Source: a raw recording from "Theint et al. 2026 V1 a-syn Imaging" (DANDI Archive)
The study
Lewy body dementias involve alpha-synuclein aggregates in cortical neurons and impaired visual perception. The authors injected primary visual cortex (V1) of Thy1-jRGECO1a mice with alpha-synuclein pre-formed fibrils, which seed aggregates, or a control solution, then imaged awake mice through a cranial window over the following months.

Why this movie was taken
It is one of many recordings collected to follow spontaneous and visually evoked activity. Mouse 758, awake and head-fixed, faces a black screen 6 months after injection; the file does not say which injection it had. The plane is in upper layers of V1, depth not given. jRGECO1a, a red calcium indicator, brightens in neurons and their processes when they fire; it does not report aggregates. Left: fluorescence. Right: rise above each pixel's baseline in the same field (dF/F, black 0%, white +83%), smoothed; faint flickering grain is photon noise. Pixels are 1.1 µm. The 59.6 s excerpt comes from a longer recording; each of 150 frames averages four raw frames (about 0.4 s), so faster events blur. Frames were rigidly aligned, but motion in depth remains and bleaching is uncorrected. No stimulus is given. The recording was not chosen for its content and may be uneventful.

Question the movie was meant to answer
What spontaneous activity, if any, occurs in this field, where and when?

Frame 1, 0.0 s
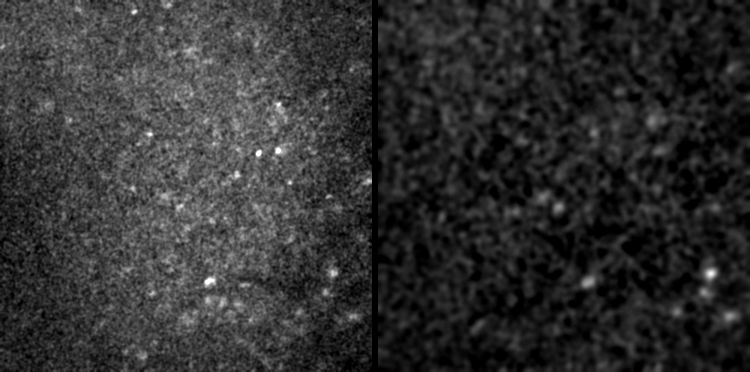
Layer 2/3 pyramidal neurons in V1 normally receive thalamic, local and feedback input, and their firing opens voltage-gated calcium channels. jRGECO1a binds the entering calcium and brightens within tens of milliseconds; in V1 of Thy1-jRGECO1a mice it then falls by half in roughly 110 to 180 ms (PMC6181368), within one frame here. Thy1 drives it mainly in pyramidal cells, more strongly in layer 5 than in layer 2/3 (PMC6181368), so deeper cells' apical dendrites may be included and inhibitory cells are largely unseen. Awake cortex stays active without a stimulus, with arousal and movement shaping that activity. The excerpt probes which structures fire spontaneously, and whether together; it cannot show aggregates or, with the injection unknown, assign a cause to any abnormality.

At the start, activity is sparse. A small cluster near the lower right edge is well above baseline, and a larger, roughly soma-sized structure left of it and a pair nearer the centre are modestly raised. These neurons or processes have probably fired recently, though a slight shift in depth could also raise several spots at once. Most of the diffuse neuropil is near baseline, with no field-wide wave. Two intensely fluorescent puncta just above and right of centre show no clear dF/F rise, so their brightness is not evidence of firing now; they may be indicator accumulated in lysosomes, known for jRGECO1a (PMC4846379), or autofluorescent lipofuscin. Many small spots could be somata or dendrites cut in cross-section.

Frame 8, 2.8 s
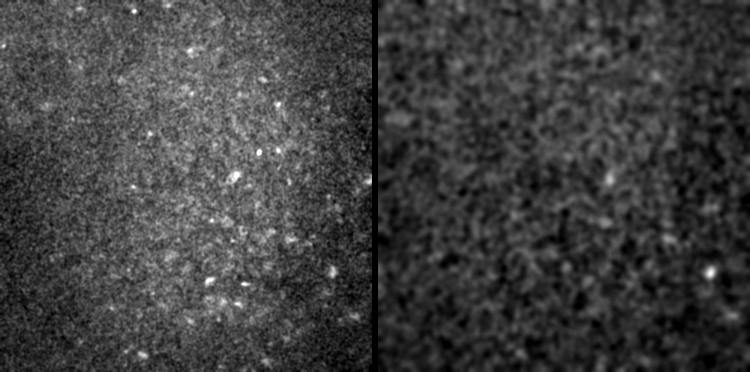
Individual V1 neurons or processes are firing in brief, scattered turns, until the neuropil starts to rise across the whole field at 2.8 s. The soma-sized structure left of the lower-right cluster rises further at 0.4 s, then returns to near baseline by 1.6 s, as expected when spiking stops and calcium is cleared. The brightest member of that cluster fades by 2.0 s and rises again at 2.4 to 2.8 s, suggesting a second bout of firing rather than one slow decay. Between these bouts, other sites peak at different times: one beside the right-hand punctum at 1.6 s, one right of centre at 2.0 s, and a soma-sized structure below the two puncta at 2.8 s. This staggered order argues against a single depth shift, though local motion could still contribute to brief rises.

At 2.8 s the diffuse neuropil is about 8% above its recent level, strongest in the upper field but present in every part of it, while the stable bright puncta keep their contrast. A depth shift therefore explains it poorly. Shared input, possibly linked to arousal, is more likely, since neuropil signal sums the axons and dendrites of many cells (PMC5519560).

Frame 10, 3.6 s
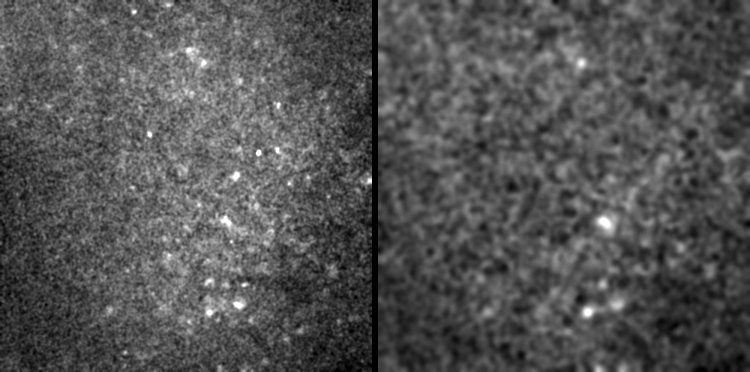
A field-wide neuropil event peaks as one set of V1 neurons hands over to another. The neuropil dips at 3.2 s, then reaches about 18% above its recent level at 3.6 s, between 11 and 19% in every part of the field. The bright puncta keep their contrast and position, so neither a brightness change nor a depth shift explains it well. Broadly shared input is the likelier source, as V1 neuropil is coherent over at least 200 µm in other recordings (PMC5519560); arousal or movement probably drives it, but neither was recorded.

The member of the lower-right cluster that fired at 2.8 s fades by 3.2 s and is nearly at baseline by 3.6 s. The soma-sized structure below the puncta also falls back, as expected when spiking stops and calcium is cleared. A structure just below that one, faint at 2.8 s, climbs through 3.2 s to a strong signal at 3.6 s, suggesting continued firing. At 3.6 s, a pair farther below, one site near the top and others at the lower edge are also raised. The shared input probably recruits these selected neurons, while most discrete sites stay silent.

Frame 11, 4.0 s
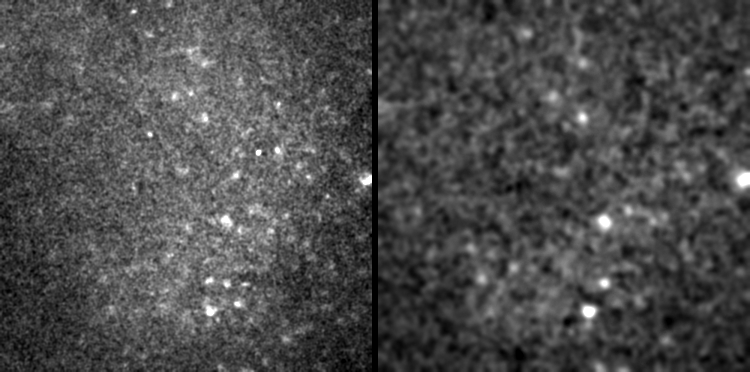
Firing recruits further V1 neurons or processes as the neuropil event begins to decline. The neuropil is still about 13% above its recent level, raised throughout the field, so the shared input or the activity it set off has not ended. A soma-sized structure at the right edge goes from near baseline to one of the strongest signals within one frame, just after the neuropil peak, consistent with a burst of spikes opening calcium channels. Because the field's border cuts it, a small local movement could still exaggerate the jump.

The structure below the puncta stays high, and because jRGECO1a in these mice loses half its signal within a frame, it has probably kept firing. In the lower pair, one member strengthens as its partner fades, and a neighbour just above brightens. These opposite changes in close neighbours favour separate firing over a uniform brightness change. Above the puncta, the earlier active site dims while others rise, but spots also appear in the fluorescence image there, so local motion remains possible.

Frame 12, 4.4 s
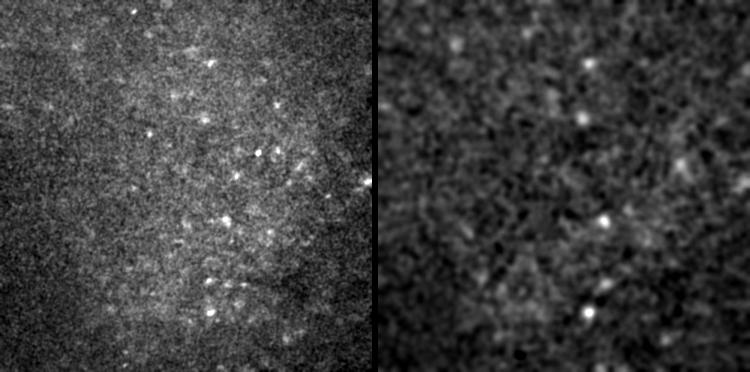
The neuropil event decays to about 8% above its recent level, still spread over the whole field, and only a few V1 neurons or processes hold their calcium high as most of the others recruited at 4.0 s decline. The structure below the puncta and the lowest bright member of the lower group remain strong, only slightly reduced. Since jRGECO1a in these mice loses half its signal in under 0.2 s once firing stops (PMC6181368), they are probably still firing.

The right-edge structure loses about half of its rise within one frame, which fits a burst that has slowed or ended. The structure also looks thinner and more drawn out in fluorescence, so movement could have exaggerated both its rise and its fall, and the burst reading remains provisional.

Below and right of the right-hand punctum, a site with a short oblique tail brightens, perhaps a dendrite or a soma with its process. Near the top, a spot brightens slightly to one side of the 4.0 s site, so a different structure or local motion is possible.

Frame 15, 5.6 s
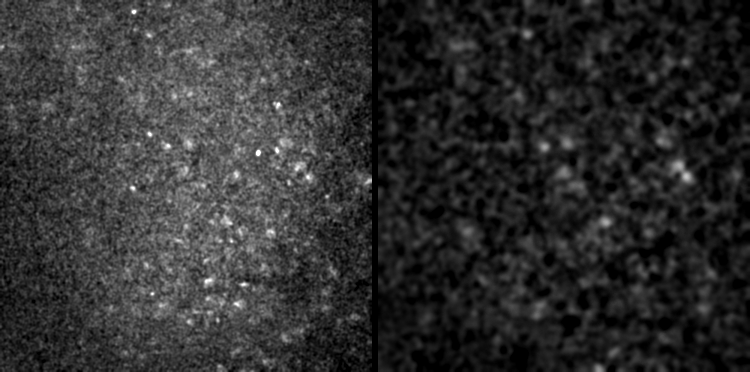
The shared event ends: neuropil stays 6 to 8% up through 5.2 s and returns to baseline by 5.6 s, as the active set of V1 neurons or processes winds down. The whole neuropil episode has lasted nearly 3 s. The structure below the puncta stays strong at 4.8 s, is still raised but blurrier at 5.2 s, and is only faint by 5.6 s. The bright lower member fades stepwise to near baseline. These declines are slower than jRGECO1a's own decay in these mice, so firing probably tapers off rather than stopping at once.

Two upper sites end more abruptly: one is gone by 4.8 s, while the other stays high until then and vanishes by 5.2 s. The indicator can fall this fast, but their spots also leave the fluorescence image, so movement out of the plane may contribute.

At 5.6 s, two neighbours below and right of the right-hand punctum and a pair left of the puncta are modestly raised. The lower of the two neighbours has been raised since 4.0 s, so it outlasts the shared event; the pair may be newly firing.

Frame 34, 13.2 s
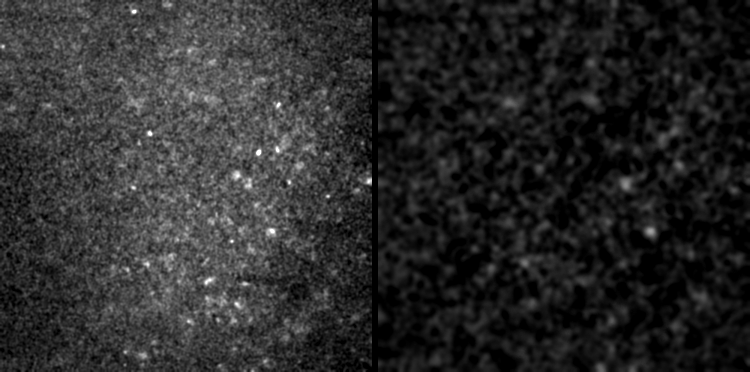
V1 activity keeps passing between small sets of neurons or processes, with one regional shared episode. The pair left of the puncta, modest at 5.6 s, is strong at 6.8 s alongside a structure near the lower edge. By 8.0 s the pair has mostly faded, and one site near the top and another toward the lower right are raised.

A site right of centre is raised from 8.8 s and the right-edge structure fires strongly at 9.2 s, both before four neighbours in the lower field peak together at 9.6 s. Neuropil then rises 5 to 9% on the right side and in the lower middle of the field, with less elsewhere, through 10.0 s. The bright puncta keep full contrast throughout, so input shared by a local group of neurons is likelier than a depth shift. The group has largely subsided by 10.8 s, when a soma-sized structure below the right-of-centre site dominates.

After a near-quiet field at 12.0 s, this structure fires again at 12.4 to 12.8 s and is fading by 13.2 s, as the right-of-centre site reappears. With the focus steady, renewed firing is the better reading.

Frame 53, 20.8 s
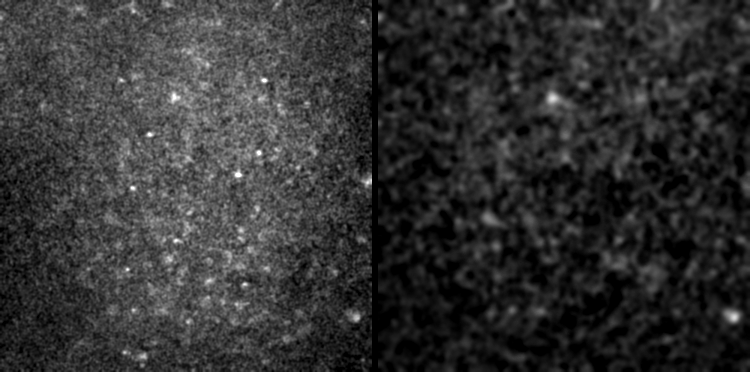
V1 activity stays sparse, peaking in a spatially restricted episode, until the neuropil rises across the whole field at 20.8 s. At 14.4 s, a neuropil patch left of and below centre rises by about 6% with a soma-sized structure at its lower border, while separate sites are raised toward the right and lower edges. A shared local input or the dendrites and axons of nearby active neurons could light such a patch, which a whole-field brightness change would not explain.

At 15.6 s, nearly all discrete dF/F signals collapse as several bright puncta dim together and the right-hand one smears, so the brain has moved in depth. The puncta stay dim until the end of this interval, so partly different cells are in view, and sites seen only now, such as those near the lower edge at 16.8 and 18.4 s, need not have changed their firing.

One upper site, weak at 19.6 s, is strong at 20.8 s, and a soma-sized lower-right structure is also high. Neuropil jumps to about 8% above baseline at 20.8 s, most in the upper field but everywhere to some degree. The displaced plane alone had left it near baseline from 18.4 to 20.4 s, so shared input is the likelier cause.

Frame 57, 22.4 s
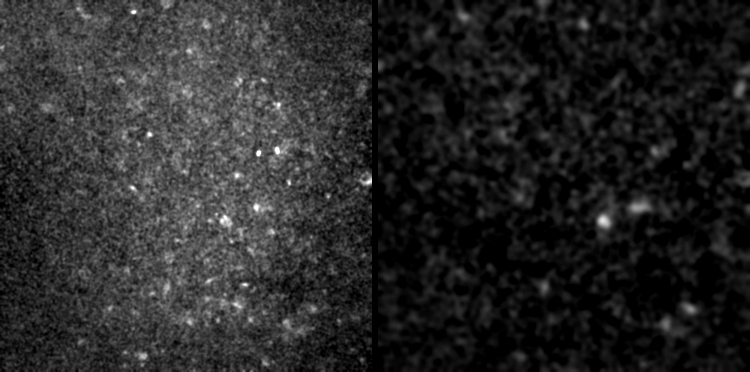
The field-wide neuropil rise continues, reaching about 10% at 21.6 and 22.0 s before ending at 22.4 s, and a soma-sized structure just below and right of centre fires near its end. This is the structure below the puncta that fired through the event at 3.6 s. It is strong at 22.0 s and stays high at 22.4 s as a neighbour joins it, so its firing outlasts the shared input that probably recruited it.

The neuropil rise is strongest in the upper and left field but reaches every part. The bright puncta recover their normal contrast by 22.0 s, ending the depth displacement that began at 15.6 s. Movement could both shift the brain and raise arousal, which would link the two, but behaviour was not recorded. The return to the earlier plane may also have sharpened the structure's onset.

The upper site active at 20.8 s loses its signal by 21.2 s and its spot leaves the fluorescence image. One site near the lower edge at 21.2 s and another above and right of centre at 21.6 s each peak for a single frame, so brief firing and depth motion are hard to separate there.

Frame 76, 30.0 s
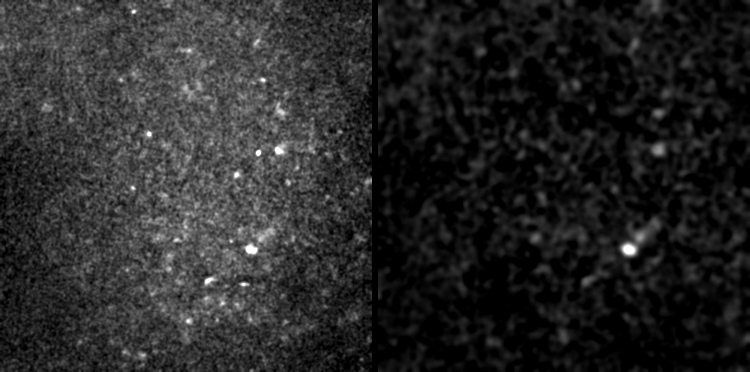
V1 activity nearly lapses, then one structure responds very strongly. The pair active at 22.4 s is back at baseline by 23.6 s, and only isolated sites appear until 27.6 s, including a weak second rise of the soma-sized structure at 24.8 s. The bright puncta stay in view through this lull, so sparse firing is more likely than lost focus. At 28.8 s several lower-field sites rise together, weakly and without a field-wide neuropil wave.

By 30.0 s these have faded, and a compact structure below and right of centre, silent at 28.8 s, has the strongest signal. A dimmer oblique tail rises with it, and a short segment roughly in line on its other side brightens. They may be a soma or thick dendrite and its branches, with spikes backpropagating to open dendritic calcium channels. However, the right-hand punctum also enlarges and gains dF/F, so motion or overlapping processes could contribute.

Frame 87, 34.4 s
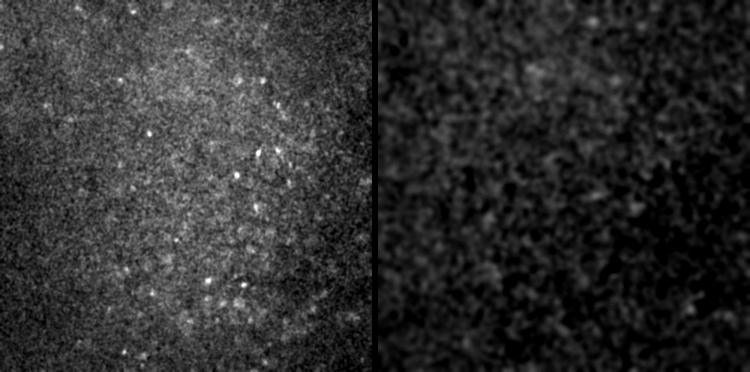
The strongly responding structure below and right of centre winds down over about two seconds as activity passes to other V1 neurons or processes, before a new field-wide neuropil rise begins. It stays bright at 30.8 s, dips, recovers slightly at 31.6 s, and is near baseline by 32.0 s. jRGECO1a decays much faster than this in these mice (PMC6181368), so the structure probably kept firing irregularly. Its oblique tail is already lost at 30.8 s. Thin processes clear calcium faster than a soma, but the right-hand punctum shrinks back too, so motion may have exaggerated the tail.

As it fades, weak neighbours rise at 31.6 s. By 32.0 s one site to its left and a structure toward the lower right are strong, with weaker upper-right sites and a neuropil patch left of centre. The lower-right structure peaks at 32.4 s and alone remains prominent at 32.8 s; it sits where the cluster member fired at 2.4 to 2.8 s, so this is probably the same neuron firing again.

At 34.4 s, neuropil rises by about 8%, strongest in the upper and left field but present throughout, without strong discrete sites. The bright puncta remain close to their usual contrast, so shared subthreshold or axonal input is likelier than a depth shift.

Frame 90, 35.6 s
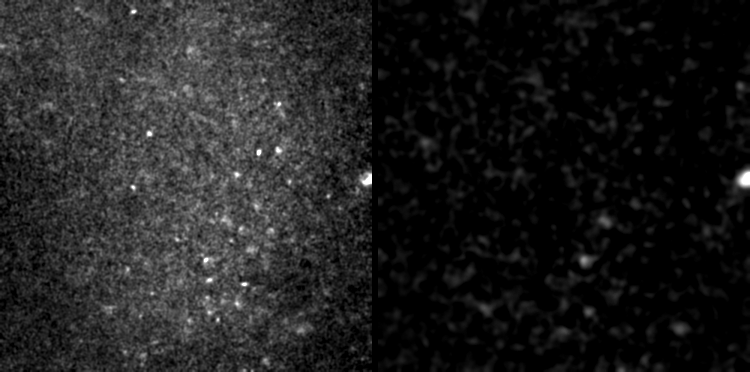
The field-wide neuropil rise peaks at 34.8 s, and one neuron or process at the right edge answers very strongly as it ends. Neuropil reaches about 10% above baseline, up to 16% in the upper field, then falls to about 3% at 35.2 s and to baseline by 35.6 s. The bright puncta stay in view with full contrast, so this is a real calcium event rather than a depth or brightness change. Dendrites and axons expressing this fast indicator could lose signal this quickly once shared input stops.

The edge structure is only modestly raised at 34.8 s, then saturates the dF/F scale at 35.2 and 35.6 s, suggesting a sustained burst of spikes. It also rose one frame after the neuropil peak at 3.6 s, so the shared input may help trigger it. The border cuts the structure, so local motion could still exaggerate the rise.

A discrete site below and right of centre, the same one that fired at 3.6 and 22.0 s, joins the neuropil peak at 34.8 s and fades by 35.6 s. Three different lower sites peak in turn for one frame each, with spots changing in fluorescence, so brief firing and motion remain hard to separate there.

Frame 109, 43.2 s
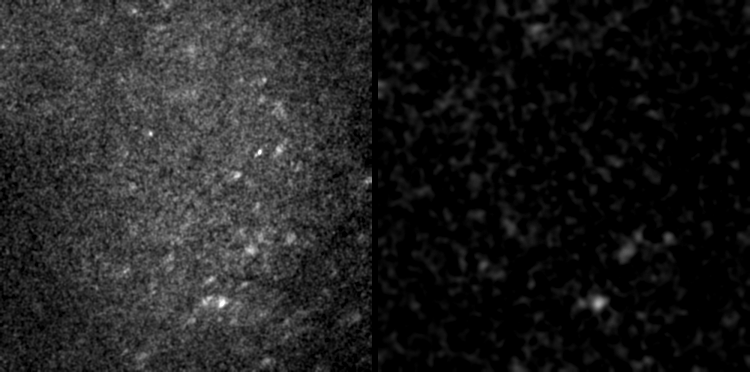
The strong response at the right edge winds down as firing passes to small sets of V1 neurons or processes in the lower and right field. The edge structure holds its peak until 36.4 s, is still high at 36.8 s and only faintly raised by 38.0 s. With bright puncta in focus and a fast indicator, this means more than a second of sustained firing that then tapers off. It fires again, more weakly, at 40.0 to 40.8 s.

At 38.0 s several close neighbours in the lower field rise together with one toward the lower right, perhaps through shared local input. One stays raised at 39.2 s, lapses by 40.8 s, fires again at 41.2 s and is strong at 42.8 to 43.2 s. Meanwhile two lower-right structures dominate at 40.8 s; the upper one persists through 42.8 s and is weak by 43.2 s.

Neuropil rises by 5 to 8% in the lower right at 40.0 s, and toward the right and lower field at 42.0 s, while the puncta stay sharp, favouring regional input over a whole-field change. It is back at baseline by 42.8 s. Only at 43.2 s do the puncta dim and smear, so motion explains neither that fall nor the onset at the lower site.

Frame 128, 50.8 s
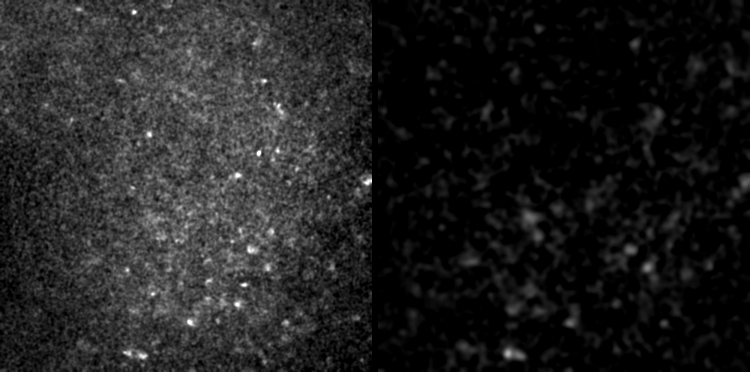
The right-edge structure fires strongly again near 49 s, after several seconds in which brain movement limits what can be read from its neighbours. From 43.6 to 48.8 s several bright puncta are dim together, and the right-hand one nearly vanishes, so the plane was displaced in depth. During this time two close neighbours on the right side appear: at 44.4 s the lower is strong and the upper modest, both decline by 47.2 s, both rise again at 47.6 to 48.0 s, and the upper alone is very bright at 48.4 s. Their appearance is probably due mainly to the new plane, but their changing balance within it suggests that they also fire separately.

The edge structure rises by 48.4 s, saturates at 49.6 s and is only weakly raised at 50.8 s. The puncta are sharp again from 49.2 s, so most of this response is a real burst and supports recurrent firing, though the border still leaves local motion a possible contributor. Neuropil is about 5% higher at 49.6 s, mainly in the upper and left field, so a smaller rise again accompanies the burst.

By 50.8 s only weak, scattered lower-field sites and one stronger structure near the lower edge remain raised.

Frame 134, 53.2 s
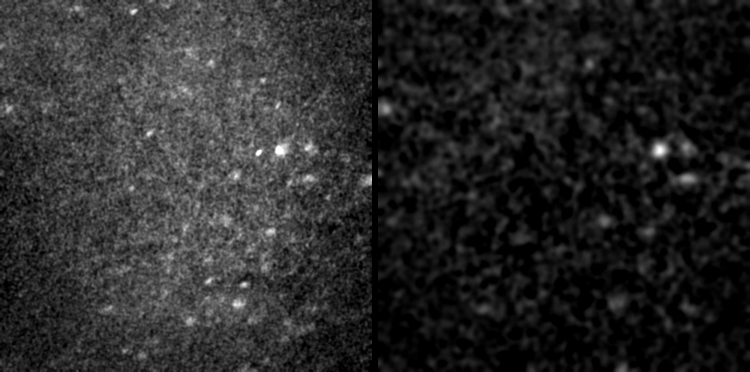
Firing moves through a few V1 neurons or processes on the right side of the field, until a new field-wide neuropil rise begins at 53.2 s. The right-edge structure, still weakly raised at 51.2 s, is back near baseline by 51.6 s, completing its decay. Meanwhile a soma-sized structure toward the lower right, the upper of the two that dominated at 40.8 s, climbs to a very strong peak at 51.6 s, declines at 52.0 s and is lost by 52.8 s. Its rim is brighter than its centre, as expected for a cell body whose nucleus excludes indicator, so this is probably one neuron firing in recurrent bursts.

The close pair to the right of the right-hand punctum then rises at 52.4 s and is strong at 52.8 s. By 53.2 s both have weakened, while a neighbour between them and the punctum peaks. These are the neighbours that appeared in the displaced plane near 44 to 48 s, and other puncta dim again at 52.0 to 52.8 s, so a depth shift probably contributes to this sequence.

Neuropil is 5 to 6% up at 51.6 to 52.4 s, dips at 52.8 s, and reaches about 9% at 53.2 s in every part of the field, strongest in the upper part. Shared input is therefore building as the local sequence ends.

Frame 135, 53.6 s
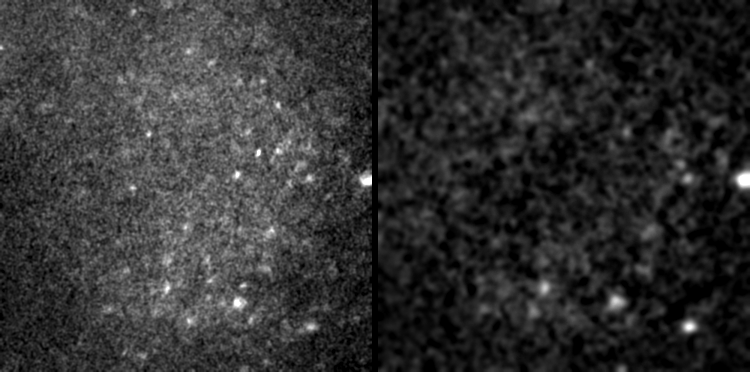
A field-wide neuropil event peaks, and the right-edge structure fires strongly again, saturating dF/F within one frame. Neuropil reaches about 14% above its recent level, between 9 and 15% in every part of the field; bleaching makes the rise look smaller against a baseline fixed for the whole clip. The bright puncta dim slightly, so the plane may have shifted, but the displacement at 44 to 48 s left neuropil near baseline. Shared input, perhaps linked to movement or arousal, is the better explanation.

The edge structure was already visible at its usual place at 53.2 s with little dF/F rise. It also fired around the neuropil peaks at 3.6 and 34.8 s, so the shared input may help trigger it. The border still prevents excluding local motion.

Three separated lower-field sites rise with it. Two have fluorescent spots that were absent or faint at 53.2 s, so a depth shift could have brought them into view; the third was already visible and is the better candidate for firing.

The structure just right of the punctum drops from a strong peak to near baseline. jRGECO1a in these mice can fall this fast, but the structure also shrinks to a small spot, so motion may contribute.

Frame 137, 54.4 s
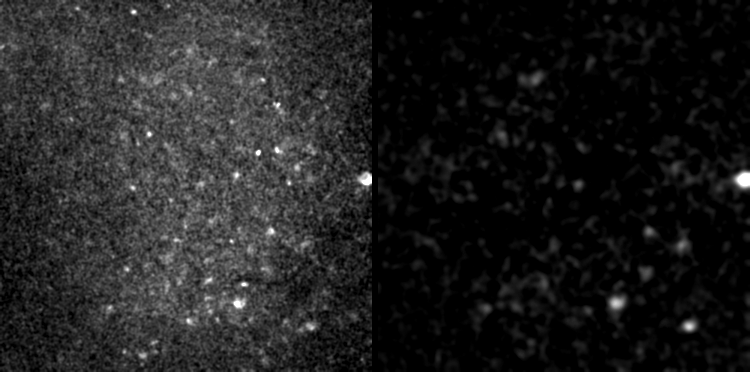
The right-edge structure keeps its calcium high while the diffuse neuropil falls to very low levels, so its burst outlasts any shared input that accompanied its onset. It has saturated dF/F since 53.6 s, and in fluorescence it now shows a bright rim around a darker centre. That pattern fits a soma whose nucleus excludes most jRGECO1a, so this is probably a neuron's cell body rather than a process, although the border cuts it. Bright puncta remain sharp, making loss of focus a weaker explanation for the neuropil drop.

Two lower-field sites strengthen at 54.0 s and weaken by 54.4 s while staying visible, consistent with a short burst followed by calcium clearance. This makes firing likelier than the momentary depth shift I considered at 53.6 s. The third, farther left, fades by 54.0 s and its spot then leaves view, so motion may have shaped its signal. Weaker sites on the right persist without a field-wide event.

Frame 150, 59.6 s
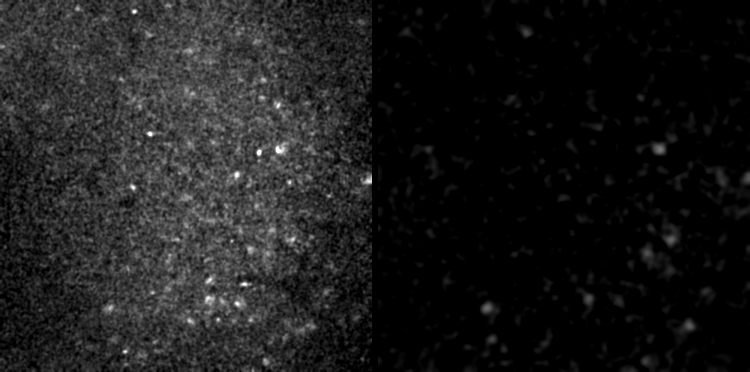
The right-edge neuron ends its burst, and firing passes to other V1 neurons or processes before activity thins out. The neuron still saturates dF/F at 55.2 s but is faint by 56.0 s. The end of firing could do this, though its visible part also shrinks at the border, so motion may have sharpened the drop.

In the lower field, the site that was strong at 54.4 s fades by 55.2 s, while its neighbour below and to the right climbs to a peak at 56.4 s, stays strong at 56.8 s and is weak by 58.0 s. The first site then rises again, modestly, by 58.0 s. Both spots remain in fluorescence, favouring separate firing over a depth shift.

Neuropil rises by about 6 to 7% across the field at 56.4 to 57.2 s with upper and lower-right sites, while the puncta stay sharp, so shared input is likely; it is low again by 58.0 s. By 59.6 s only weak, scattered sites remain. Overall, the excerpt shows sparse, staggered firing of individual structures, set against repeated field-wide neuropil rises of about 10 to 18% near 3.6, 22, 34.8 and 53.6 s. Few discrete structures join each one, but the neuron at the right edge fires around three of them.

